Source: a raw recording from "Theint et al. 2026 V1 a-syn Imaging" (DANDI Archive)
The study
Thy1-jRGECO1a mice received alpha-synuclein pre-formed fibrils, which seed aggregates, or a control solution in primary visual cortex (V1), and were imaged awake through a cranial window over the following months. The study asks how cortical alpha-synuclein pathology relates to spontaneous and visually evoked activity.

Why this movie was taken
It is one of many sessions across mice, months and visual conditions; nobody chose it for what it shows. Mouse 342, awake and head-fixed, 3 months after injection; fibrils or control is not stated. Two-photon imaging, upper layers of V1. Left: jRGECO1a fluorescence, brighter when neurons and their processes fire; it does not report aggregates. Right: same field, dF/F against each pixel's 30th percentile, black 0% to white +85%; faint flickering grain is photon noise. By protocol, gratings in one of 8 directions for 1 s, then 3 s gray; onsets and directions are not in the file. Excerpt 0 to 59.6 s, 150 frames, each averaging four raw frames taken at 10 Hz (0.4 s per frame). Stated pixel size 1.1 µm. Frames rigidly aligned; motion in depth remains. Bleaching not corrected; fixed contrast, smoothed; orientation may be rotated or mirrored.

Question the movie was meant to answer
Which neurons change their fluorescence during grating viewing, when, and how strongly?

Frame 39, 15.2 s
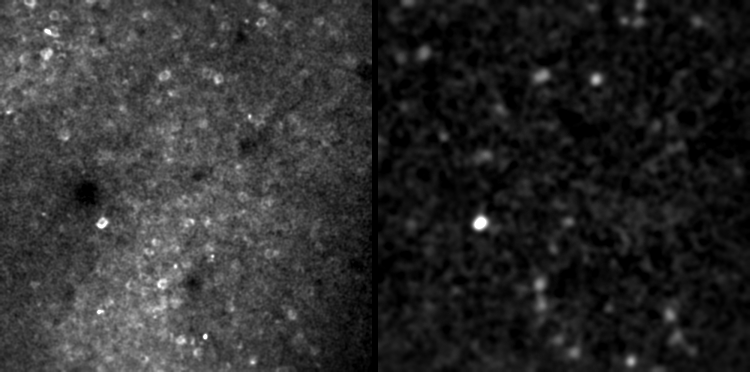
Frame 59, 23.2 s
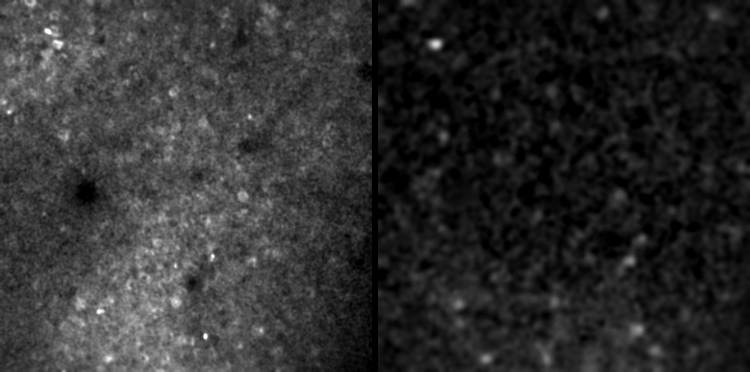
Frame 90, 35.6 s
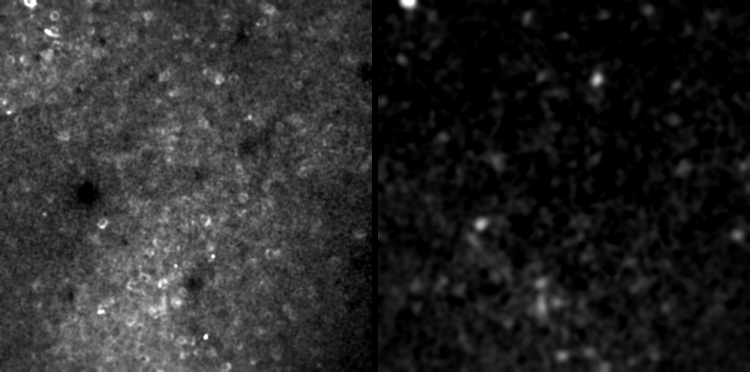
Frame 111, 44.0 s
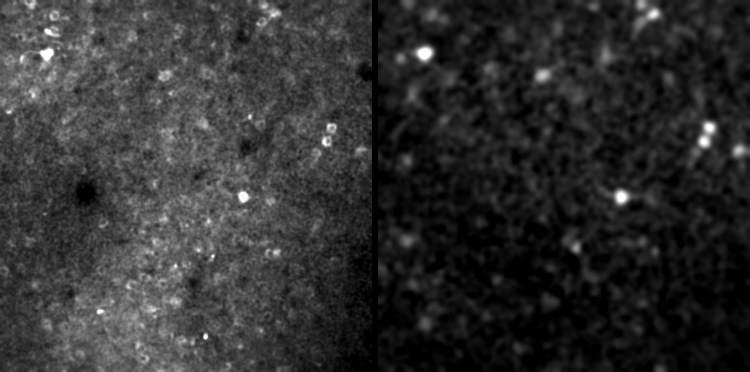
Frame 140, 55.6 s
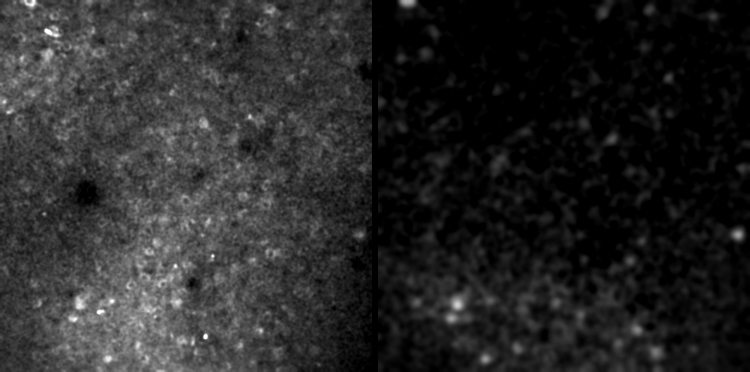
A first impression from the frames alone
A right-flank neuron fires mainly during presumed gray and stops at the next presumed grating onset: candidate suppressed-by-contrast cell. Seen: it is bright from 32.0 s, peaks at 33.6 s, holds above 50% to 34.8 s and is near baseline at 35.2 s, just as neuropil and other cells rise. It is also lit at 2.8, 13.6-14.4, 18.4, 34.0 and 42.4 s, mostly late in the presumed gray. It joins the off-beat event at 25.2 s and has some signal at 3.2 s, so the avoidance is not perfect. Established: mouse visual pathway contains cells suppressed by contrast. Inference: gratings inhibit this cell, or it follows luminance or arousal between gratings.

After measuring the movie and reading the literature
A visual neuron that goes quiet during gratings
One neuron in mouse visual cortex glows during the presumed blank gray screen and dims about every four seconds, just after its neighbours light up to what is presumably a moving striped pattern, in 14 of 14 repeats of a one-minute clip, though only faintly in the last four.

What could not be tested comes first: the file has no stimulus log, no contrast series and no long gray baseline. Onset is inferred from the field, which brightens every 4.0 s, the period the protocol predicts. Inhibition as a mechanism is untested.

What is seen is firm. Folded on that clock, the soma at (317,153) is at its floor from about 0.4 to 1.6 s after the population rise, then recovers and stays up. It is lower in the grating phase in 14 of 14 cycles after neuropil subtraction (p=5e-5) and in 13 of 14 without it (p=5e-5). The fall is about 20% of raw brightness. Landmarks around it keep sharpness and position. The reader's refuting outcomes, a flat phase histogram and a drop that vanishes without correction, did not occur, within 14 cycles only.

Some measurements limit this. The modulation is 0.18-0.43 dF/F in cycles 1-10 but 0.03-0.14 in the last four; bright frames occur in 2 of 14 presumed grating phases; the effect survives a one-frame shift of the assumed onset but not two. One neighbour, 14 px away, also rises slightly in gray.

The late-gray level is flat (slope -0.003 +/- 0.018 per frame), which fits tonic activity released from suppression better than a brief offset burst. I give suppression by gratings about 70% and a slow sustained response to gray or offset about 20%. Suppression across directions is an inference from 14 presentations of 8 directions.

The cell is not unique. In five grating movies, 13 of 813 cells show the pattern at >0.1 dF/F against 0 of 813 blank patches; this includes 5 of 164 here and covers four of the five movies. A looser test passes 75 of 813 cells but also 7 blank patches, because neuropil dips after gratings. The black-screen movie has 0 of 186. One black-screen movie is a thin control, taken two months later.

Processing is an unlikely source: the traces use the fluorescence panel, not the dF/F panel, and averaging, alignment and smoothing act equally on the black-screen movie.

The nearest paper opened, PMC7591255, states that 1-5% of visual neurons are suppressed by all gratings and names VIP interneurons as a major V1 source. The 1.6% found here sits in that range. What remains new is a single example in a presumably excitatory Thy1 cell. PMC7092962 warns of vessel shadowing; the surrounding tissue changes too little for that here. The source paper could not be opened, the record is silent, and treatment is undisclosed, so nothing is claimed about synuclein.

Next step: the whole session with logged onsets and directions.

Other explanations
1) Delayed sustained response to grating offset or gray, without inhibition: about 20%. For: late rise. Against: flat, not decaying. Not excluded.
2) Luminance step rather than contrast: cannot be separated; cuts across the main reading and rival 1.
3) Arousal or running entrained by the stimulus: about 5%. Behaviour not recorded in the file; could also explain the fading in the last four cycles.
4) Motion or focus locked to the stimulus: about 2%. Landmark correlation and shifts flat; of three adjacent somata, two are flat and one (14 px away) also rises by 9 units in gray, 11/14 cycles, versus 27 for the cell, so slight shared signal or a second such cell is possible.
5) Vessel shadow or neuropil subtraction: about 3%. PMC7092962 warns of shadowing. Neuropil here dips about 3% (to 88.7-93.3 from 93-95 units) against 20% in the cell. It does produce weak false positives: 3/164 blank patches here and 4/154 in rec_16235876 pass the loose test.
6) Chance: p=5e-5 on raw and corrected traces; 0/186 in the black-screen movie.

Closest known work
Nearest: PMC7591255 (eLife 2020; opened). Same: mouse V1, 8-direction gratings, cells below their blank level; says 1-5% of visual neurons have long been reported as suppressed by all gratings. Differs: GCaMP6f, logged stimuli and contrast series, VIP cells named as a major source. Left as new: one example in a Thy1-jRGECO1a (presumably excitatory) cell in a synuclein-study mouse; no new principle.
PMC7092962 (opened): vessel shadowing can give negative dF/F; a method warning.
PMC7237886 (opened): gratings with gray periods in V1; passages found do not describe suppressed cells.
PMC8643497 (opened) and PMC10727357 (opened): no match for the terms searched.
PMC11717361 (abstract only): contrast suppression in mouse retinal ganglion cells.
de Vries et al. 2020: known only as cited in PMC7591255; the id tried was not available.

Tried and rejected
Noise or picked frames: rejected by folding all 14 cycles. Neuropil or baseline artefact: rejected for this cell by the raw test. Focus and lateral motion: flat by phase. One dominant cycle: 0.23 becomes 0.22 without it. Display and processing: traces come from the left fluorescence panel, so the right panel's per-pixel 30th-percentile baseline cannot create them; 4-frame averaging, rigid alignment and 1 px smoothing blur timing to 0.4 s but would act equally on the black-screen movie, which has 0/186; the 60 s excerpt limits the test to 14 cycles. Weak census: blank patches pass the loose test in 7 of 813 (3, 0, 4, 0, 0) versus 75 of 813 cells; at >0.1 dF/F, 0 of 813 versus 13 of 813. Matching the cell at 1 month: fit residual up to 7 px (one vessel 19 px), soma correlation 0.19, no match claimed. Link between gray activity and the cycle's population response: r=-0.15, none.

